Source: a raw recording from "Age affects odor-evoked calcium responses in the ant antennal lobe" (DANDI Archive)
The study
The authors image odour-evoked calcium signals in the antennal lobe of living clonal raider ants (Ooceraea biroi), and ask whether odour coding differs between young, nurse-like workers (about two weeks old) and older, forager-like workers (about two months old). Ants received five general odorants, two alarm pheromones or paraffin oil solvent; odours were at 3% or 48%.

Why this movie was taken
It is one of many recordings in that collection, not chosen for what it shows. An 18-day-old worker from the young group received 48% 3-hexanone, a general odorant, triggered from 2.4 to 7.4 s. GCaMP6s in Orco-positive olfactory sensory neurons reports calcium in their axons in the glomeruli. Right lobe; up is lateral, right is anterior. Top row: mean of 4 planes 25-70 µm deep; bottom: 85-130 µm. Left: fluorescence; right: dF/F against the first 3 volumes (dark grey no change, brighter a rise, black a fall). 40 volumes, 1.21 s apart, 0-47.18 s; 0.385 µm per pixel. Only 8 of 33 planes are used, so some glomeruli are missed. Planes were aligned in x and y only; depth shifts can cause flicker or mottling, and bleaching slow dimming.

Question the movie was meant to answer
Does calcium in the glomeruli change around the 3-hexanone stimulus and, if so, where, when and for how long?

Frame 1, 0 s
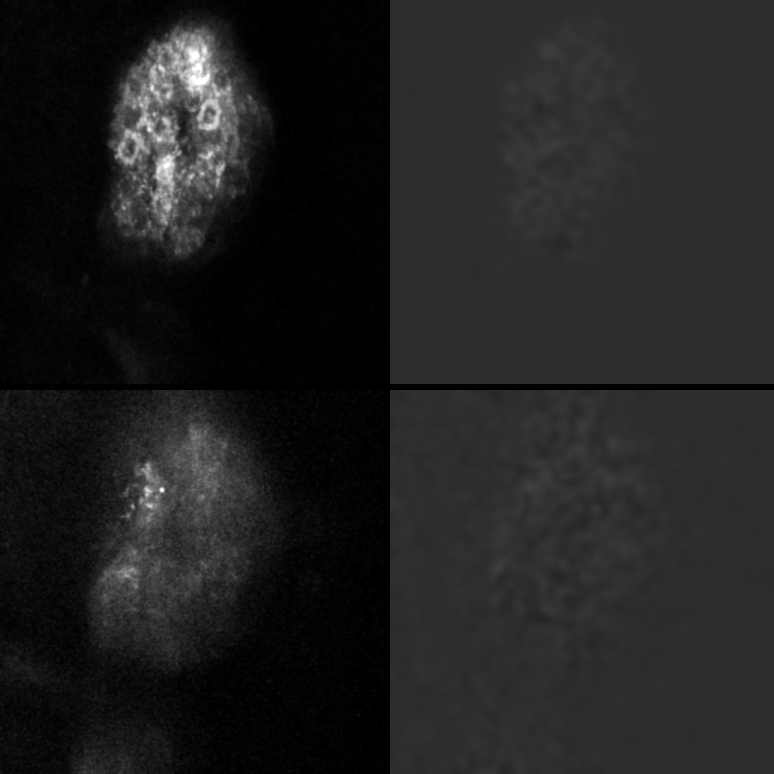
The antennal lobe is at rest, before odour reaches the antenna. It is the ant's first olfactory relay, packed with roughly 500 glomeruli in this species. As known from insects generally, each sensory neuron typically uses one odorant receptor paired with Orco, and neurons sharing a receptor send their axons to a common glomerulus. Odour opens the receptor channel, spikes run down the antennal nerve, and calcium entering the terminals drives transmitter release onto projection neurons and local interneurons. GCaMP6s reports that presynaptic calcium only, so the experiment asks which input channels 3-hexanone recruits, and for how long.

In the shallower planes, sensory axons outline tightly packed glomeruli, several as rings with dark centres, probably because terminals crowd the rim and leave the core to other neurites. Brightness differences between glomeruli at rest mix indicator level, axon density and resting calcium, so they do not show activity. The deeper lobe is dimmer and blurred, partly from light scattering, apart from a speckled cluster of axonal material along its posterior side. dF/F is nearly flat at both depths; because this volume helps define the baseline, that is expected, and the faint mottling sets the noise against which any response must stand out.

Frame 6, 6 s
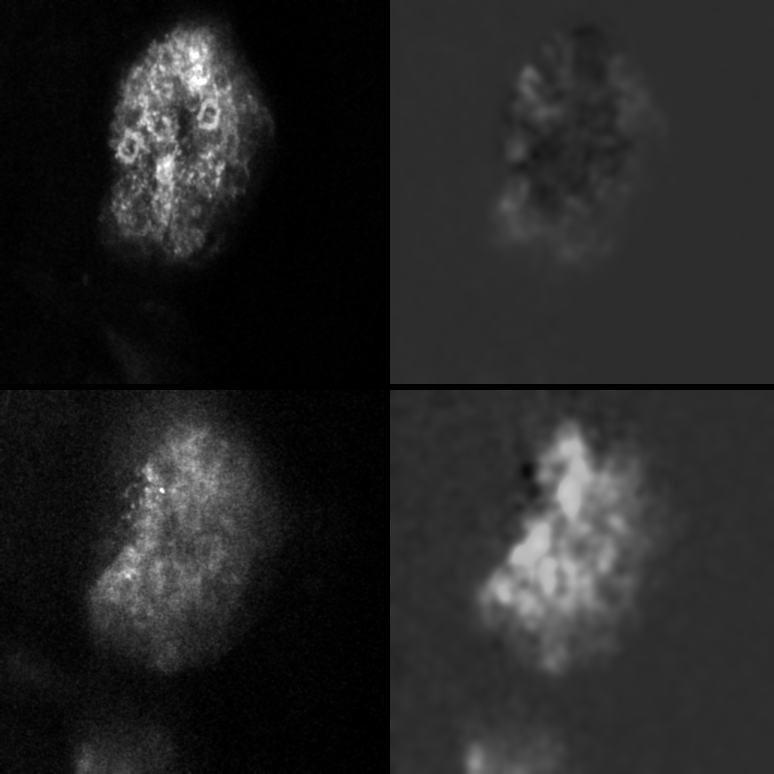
The sensory axons are now responding to 3-hexanone, mostly in the deeper lobe. Calcium there is still flat at 4 s, rises faintly at 5 s and strongly by 6 s, with the odour still on. The response therefore begins between about 1 and 2.5 s after the trigger; this lag is probably mainly odour delivery, plus slow GCaMP6s kinetics, since transduction and spike conduction take far less time.

The rise is strongest along the deep lobe's posterior side, where raw fluorescence has nearly doubled in places, with weaker patches further anterior, so several input channels are probably recruited together; at 48%, the odour may also engage low-affinity receptors. Scatter blurs single glomeruli, so they cannot be counted. Shallow glomeruli change less: posterior-lateral and posterior-medial groups and the margins begin to rise, while the centre stays within a few percent of its level before the odour, arguing against a lobe-wide brightening.

The speckled posterior cluster also changes shape beside a local fall, so slight movement contributes there. A structure medial to the lobe rises too, possibly the opposite antennal lobe.

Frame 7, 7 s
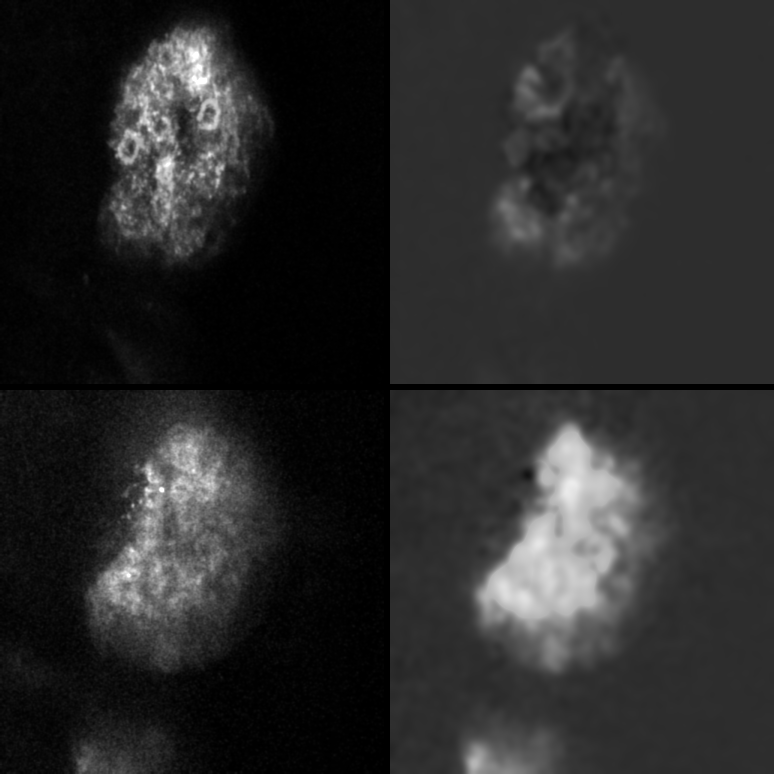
The sensory axons in the deep lobe are still loading calcium as the odour pulse nears its end, so entry through spiking terminals still outpaces clearance. Separate patches at 6 s have become a nearly continuous active region from the lateral tip to the posterior-medial side, and these terminals now look brighter in raw fluorescence too. Probably some channels are strengthening while slower or less sensitive ones join, although scatter and the averaging of planes also merge neighbours. Small gaps and the weaker anterior and medial margins show that recruitment is still uneven.

The local fall beside the speckled posterior cluster has shrunk while the response grew, so movement cannot explain most of the rise. In the shallow lobe, an arc of posterior-lateral glomeruli and a posterior-medial group strengthen, though far less than the deep terminals. The centre sits only about 3% below its starting level, no lower than at 5 s when the response had barely begun, so slight bleaching explains it without inhibition. The structure medial to the lobe also brightens further.

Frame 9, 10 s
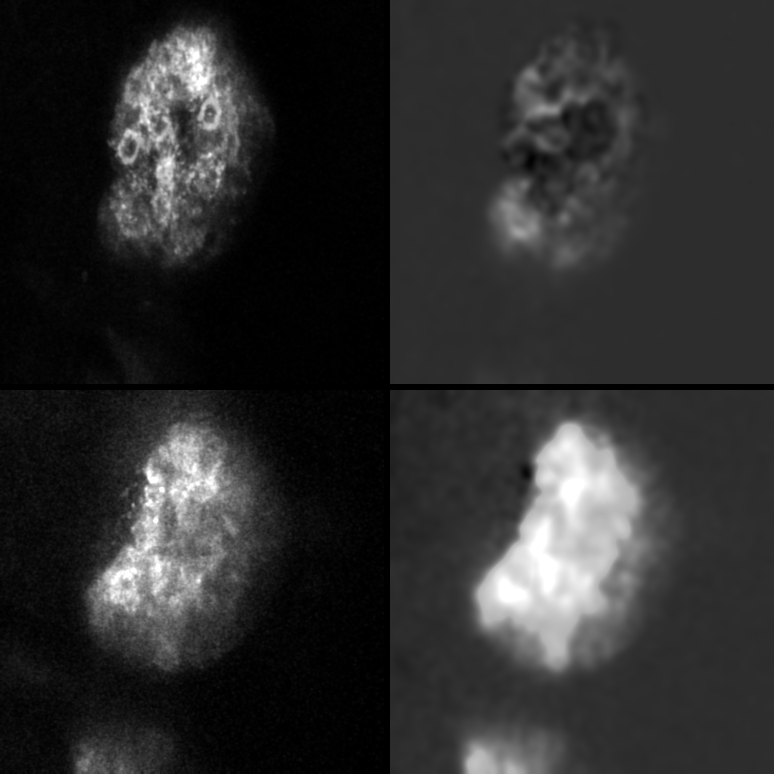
The deep sensory axons keep gaining calcium about two seconds after the odour command ended. Odour probably still lingers at the antenna, consistent with the similar lag at onset; continued receptor firing and slow GCaMP6s kinetics could add to the delay. Through 8 and 10 s, the gaps inside the active region close and a weak patch at the medial edge joins it, while the anterior-medial margin stays weaker. Three stronger zones (lateral-central, central and posterior-medial) now stand out, so inputs differ in strength even where they appear merged. The raw signal from these terminals rises too, as does the structure medial to the lobe.

In the shallow lobe, the posterior-medial glomeruli are now roughly three quarters brighter than at rest in raw fluorescence. They overlie one of the strongest deep zones, so stray light from below may add to this, but the steady climb since 6 s makes real calcium entry likely. The posterior-lateral arc stays bright and a short streak along its medial edge strengthens, so these glomeruli probably respond as well. The centre acquires adjoining bright and dark edges within one volume, which suggests slight tissue movement rather than inhibition.

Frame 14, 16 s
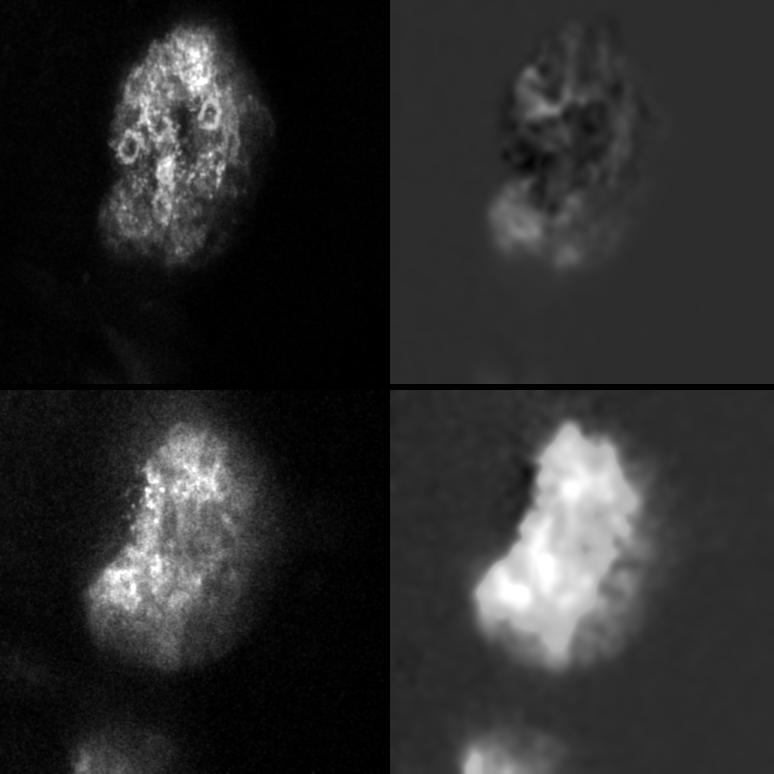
The deep sensory axons pass their calcium peak at about 11 to 12 s and then begin a slow decline, so clearance now slightly outpaces entry. At 16 s, almost 9 s after the odour command ended, most of the active region is still well above baseline. GCaMP6s decay alone would probably have removed more of the signal, so lingering 3-hexanone, continued receptor firing or slow calcium extrusion from heavily loaded terminals probably sustains it. In Drosophila, calcium in some receptor axons outlasts even near-rectangular odour pulses (PMC5960692), so poor odour clearance is not the only candidate.

The lateral-central, central and posterior-medial zones and the weaker tissue anterior to them have all fallen to about four fifths of their peak rise. The same input pattern therefore persists as it weakens, with no new channels clearly joining. The structure medial to the lobe also fades slightly.

In the shallow lobe, the posterior-medial glomeruli and the lateral part of the posterior-lateral arc each lose about a third of their rise, matching the deep time course and supporting a real response in both. The short streak at the arc's medial edge hardly decays, and a ring-shaped posterior glomerulus slips below baseline; both look more like a lasting depth shift, though sustained activity in the streak remains possible.

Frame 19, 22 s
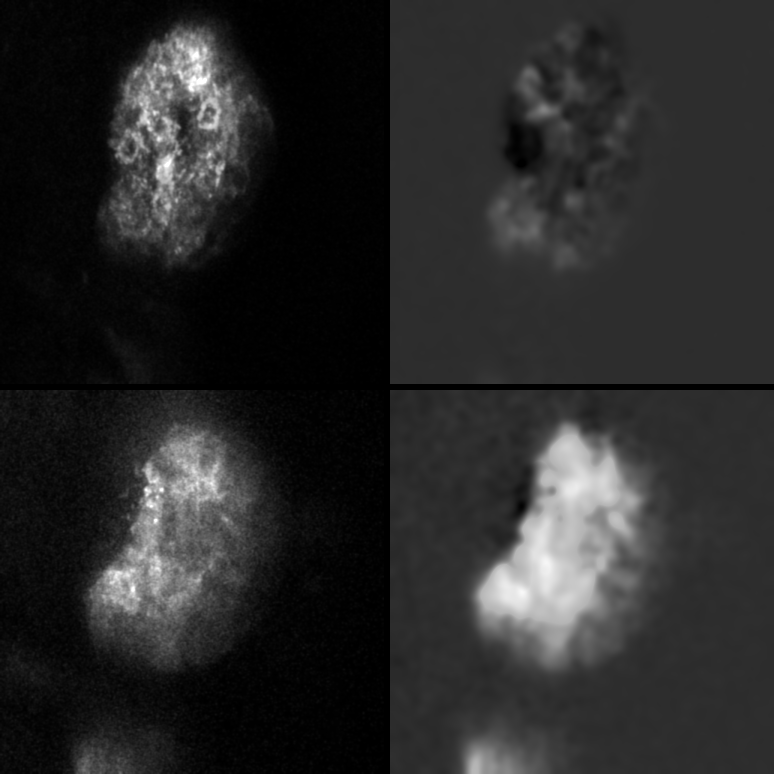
The deep sensory axons keep losing calcium, but slowly: almost 15 s after the odour command ended, most of the active region is still well above baseline, and the strong zones keep about 60% of their peak rise. Nothing falls abruptly, so clearance only slightly exceeds whatever entry remains, and lingering odour, prolonged firing or slow extrusion remain possible.

The decline exposes uneven inputs again. The lateral-central, central and posterior-medial zones dim but stay among the strongest, while darker gaps open along the anterior side from about 17 to 21 s. The tissue there has kept nearly the same share of its own, smaller peak as the strong zones, so proportional decay of weakly driven channels explains most of the gaps without an earlier drop-out. The structure medial to the lobe fades in parallel.

In the shallow lobe, the posterior-medial glomeruli weaken further, again following the deep time course. A ring-shaped posterior glomerulus dims as a dark patch deepens around it, most clearly by 22 s, while nearby signals rearrange; a depth shift explains this better than inhibition.

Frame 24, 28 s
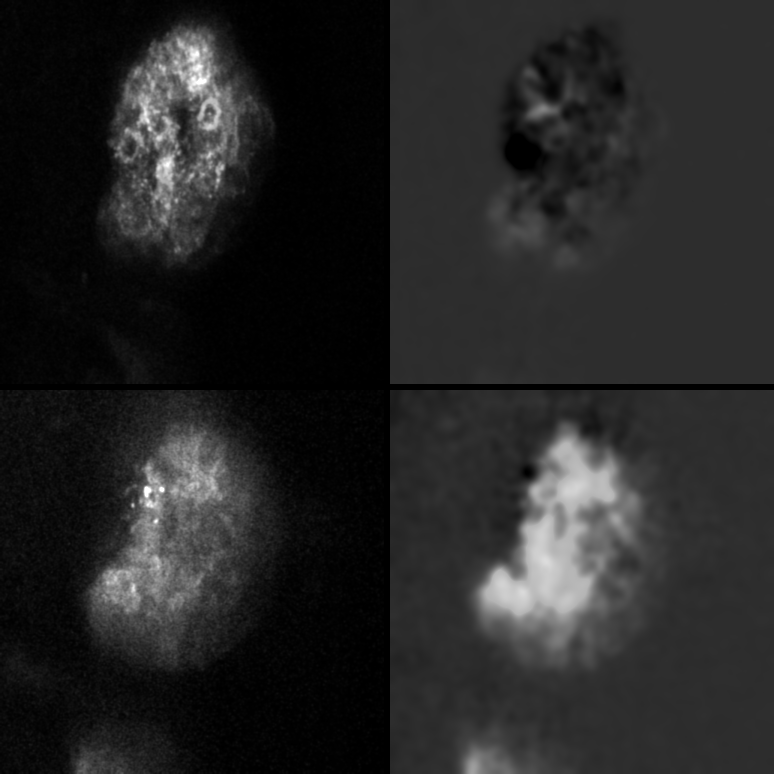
The deep sensory axons go on clearing calcium slowly and smoothly, yet about 20 s after the odour command ended much of the active region is still clearly above baseline. The lateral-central, central and posterior-medial zones persist, but they are separating: from about 24 s a narrow gap opens between the first two, a notch deepens between the last two, and the anterior gaps widen. This probably exposes weaker inputs between strongly driven groups of glomeruli as overlapping scattered light fades, though bleaching could add to the decline. No new channel joins, and the structure medial to the lobe fades too.

In the shallow lobe, the posterior-medial glomeruli are now only weakly above baseline, still following the deep decay. The dark patch over the posterior ring-shaped glomerulus becomes rounder and deeper, while the speckled posterior cluster below sharpens into fewer, brighter points. Such changes at both depths fit gradual tissue drift better than inhibition or renewed odour activity.

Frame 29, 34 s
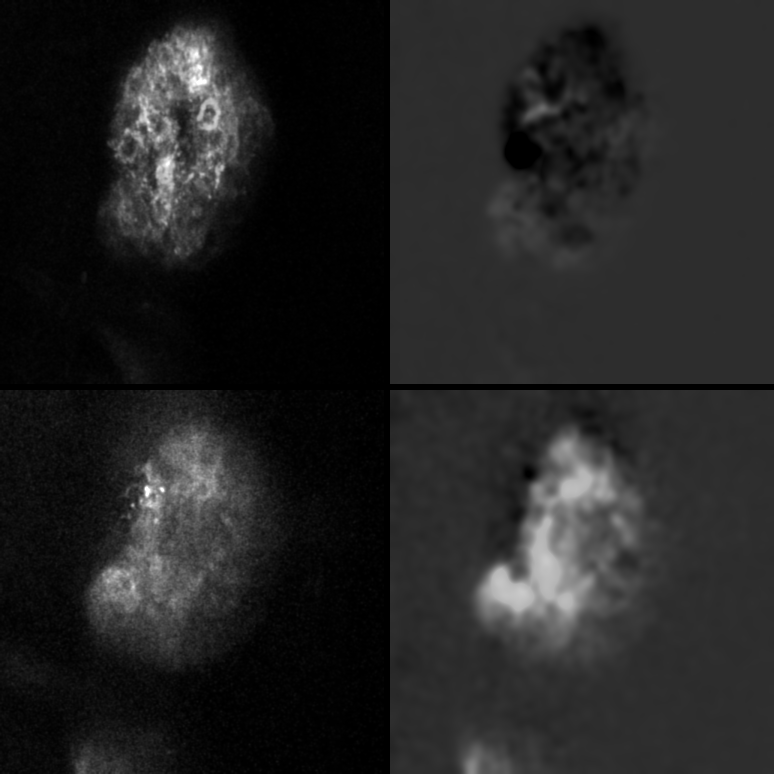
The deep sensory axons keep clearing calcium, about 26 s after the odour command ended, and the inputs still fade almost in proportion to their peaks. The lateral-central zone shrinks to a small core and the central zone narrows to a posterior strip plus small medial patches, each now near 28% of its peak rise; the posterior-medial zone dims less, to about 34%. Anterior to the strip, a broad hollow opens, bordered by a weakly active rim, mainly because that tissue was weakly driven from the start. The posterior-medial lead is small: those terminals may clear calcium more slowly, or their receptors may still respond to residual odour. Drift is as likely, because a rounded glomerular outline sharpens there in raw fluorescence. A brief dip at 29 s appears at both depths and partly recovers at 30 s, while the structure medial to the lobe hardly notices it, so it is probably a small shift of the lobe within the slow decline. The medial structure itself goes on fading.

In the shallow lobe, the posterior-medial glomeruli are only slightly above baseline, while the round posterior dark patch stays nearly fixed. That stability fits a lasting displacement better than an odour-driven fall.

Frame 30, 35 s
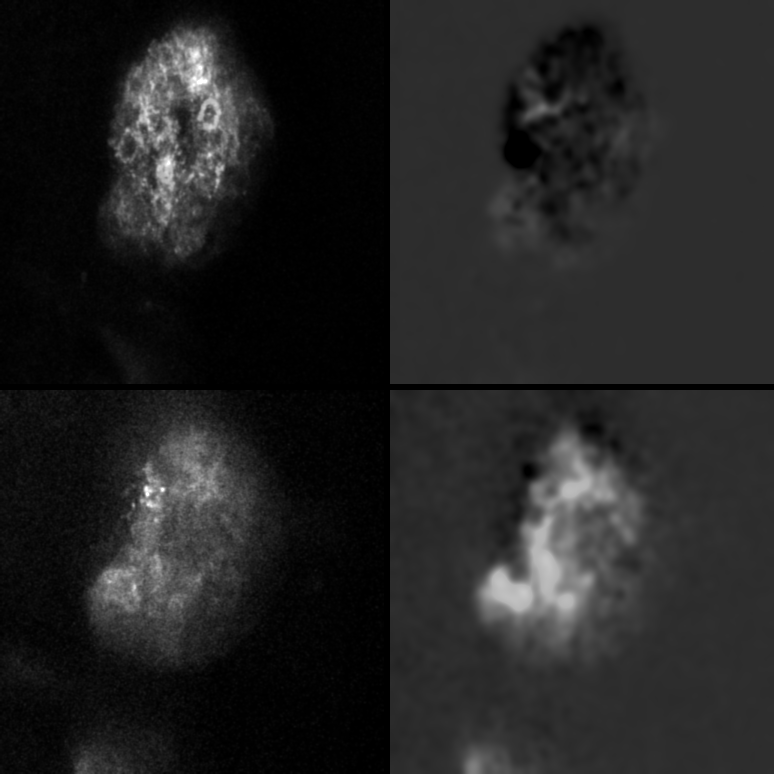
The deep sensory axons change little in this one volume, continuing their slow calcium clearance about 28 s after the odour command ended. The posterior-medial terminals hold almost the same strong signal, while the lateral-central core narrows and the brightest part of the central strip shortens slightly. All three zones lose only a few percent of their remaining rise, close to the flicker between neighbouring volumes, so no channel can be said to have just switched off. The rounded posterior-medial outline looks less complete in raw fluorescence while its dF/F barely changes, but one volume cannot separate retained calcium from lasting drift there.

In the shallow lobe, a small dark patch near the medial end fades within this single volume, which fits flicker better than release from inhibition. The round posterior dark patch persists, again consistent with a lasting displacement, and the posterior-medial glomeruli remain only faintly above baseline.

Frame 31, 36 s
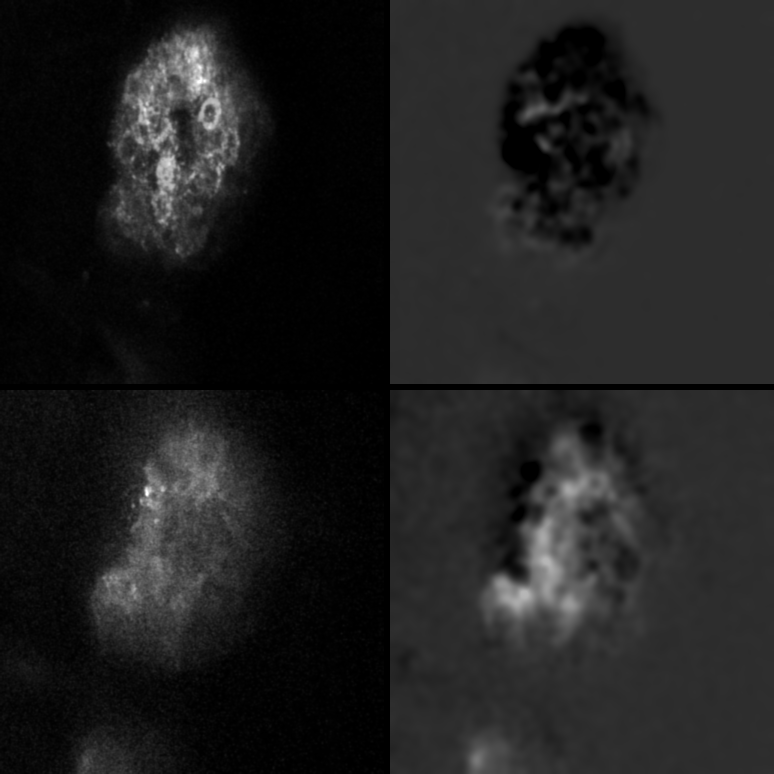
The lobe most likely shifted in depth within this one volume, so the abrupt drop in signal should not be read as the sensory axons suddenly emptying of calcium. The three strong deep zones lose a third to nearly a half of their remaining rise, and the shallow lobe loses about a tenth of its fluorescence, including glomeruli that barely responded to 3-hexanone. The raw glomerular outlines rearrange too: several posterior rings change shape, and the speckled deep cluster loses bright points while dark spots spread beside it. The structure medial to the lobe hardly changes, so the imaging light did not simply dim. A sudden halt in firing might lower the deep signal this quickly, and lobe-wide inhibition could lower terminal calcium, but neither would redraw anatomy. A muscle contraction or haemolymph movement may have displaced the brain.

Beneath the drop, the deep posterior-medial and central terminals remain the most elevated, so some odour-evoked calcium probably persists. The posterior-medial dF/F falls as its rounded outline blurs, level now with the central strip, so displacement probably supplied much of its small earlier lead.

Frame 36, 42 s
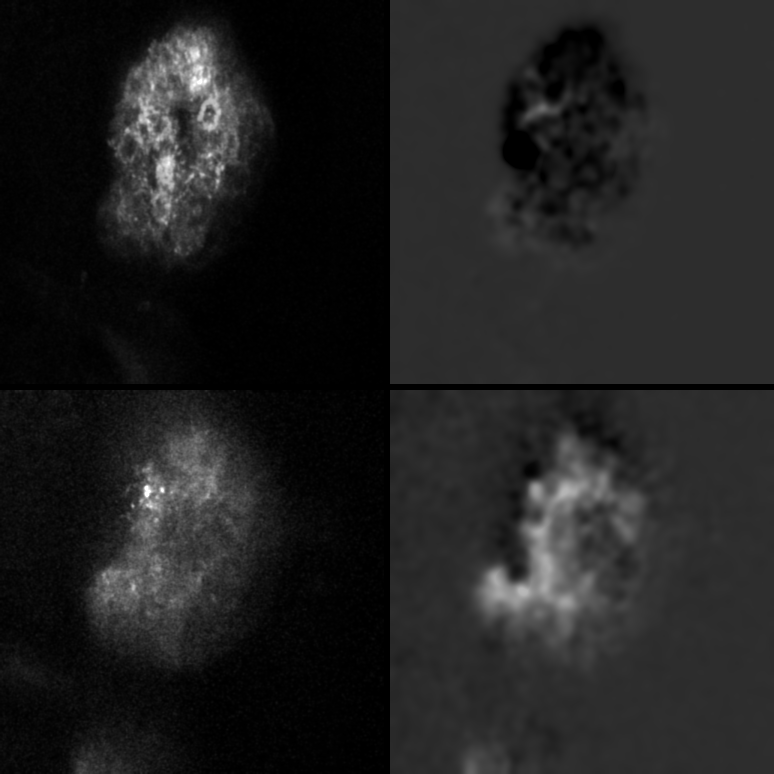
The deep sensory axons still hold odour-evoked calcium about 35 s after the odour command ended, and their slow clearance resumes once the disturbance at 36 s partly reverses. By 38 s, dF/F rebounds at both depths and the speckled posterior cluster regains bright points. With no new odour pulse, so rapid a joint recovery supports transient displacement over emptying and refilling of terminals. Signal drops again by 40 s at both depths, probably from a smaller shift, then changes little through 42 s.

The posterior-medial zone and central strip remain strongest around the anterior hollow. Their strength at 38 to 39 s shows that the 36 s drop hid retained signal, although displacement still prevents an exact decay rate. A patch on the anterior rim is clearer than at 36 s but follows the shift, so it is not a new channel. The structure medial to the lobe fades further.

Shallow glomeruli remain broadly below baseline; lasting depth shift plus bleaching explains this better than inhibition, since the round posterior dark patch keeps its place.

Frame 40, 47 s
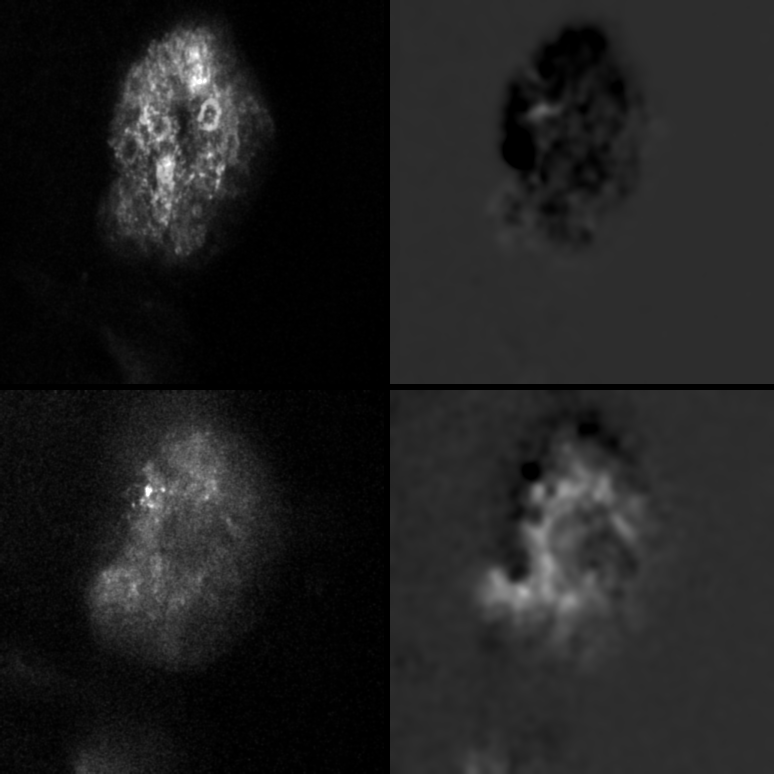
The deep sensory axons continue their slow calcium clearance but have not returned to rest when recording ends, about 40 s after the odour command. The posterior-medial zone and the strip along the posterior side of the hollow dim slightly yet keep their pattern. They stand out mainly because they were driven hardest: the lateral-central, central and posterior-medial zones all end near 15% of their peak rise, so none clearly outlasts the others. The lateral tip sinks toward baseline, and the patch on the anterior rim thins to a streak. A small rise around 45 s is no larger than flicker, and the structure medial to the lobe approaches baseline.

Some of the final loss is probably displacement: the speckled posterior cluster changes shape, and the posterior dark patch lengthens laterally from about 44 s. Bleaching probably contributes too, and by lowering every trace it would push weakly driven tissue such as the lateral tip to apparent baseline first.

The response therefore outlasts this recording. Lingering odour, prolonged receptor firing and slow calcium extrusion remain unresolved, but the shared decay favours a cause common to all channels, such as slow odour clearance, over differences between terminals.

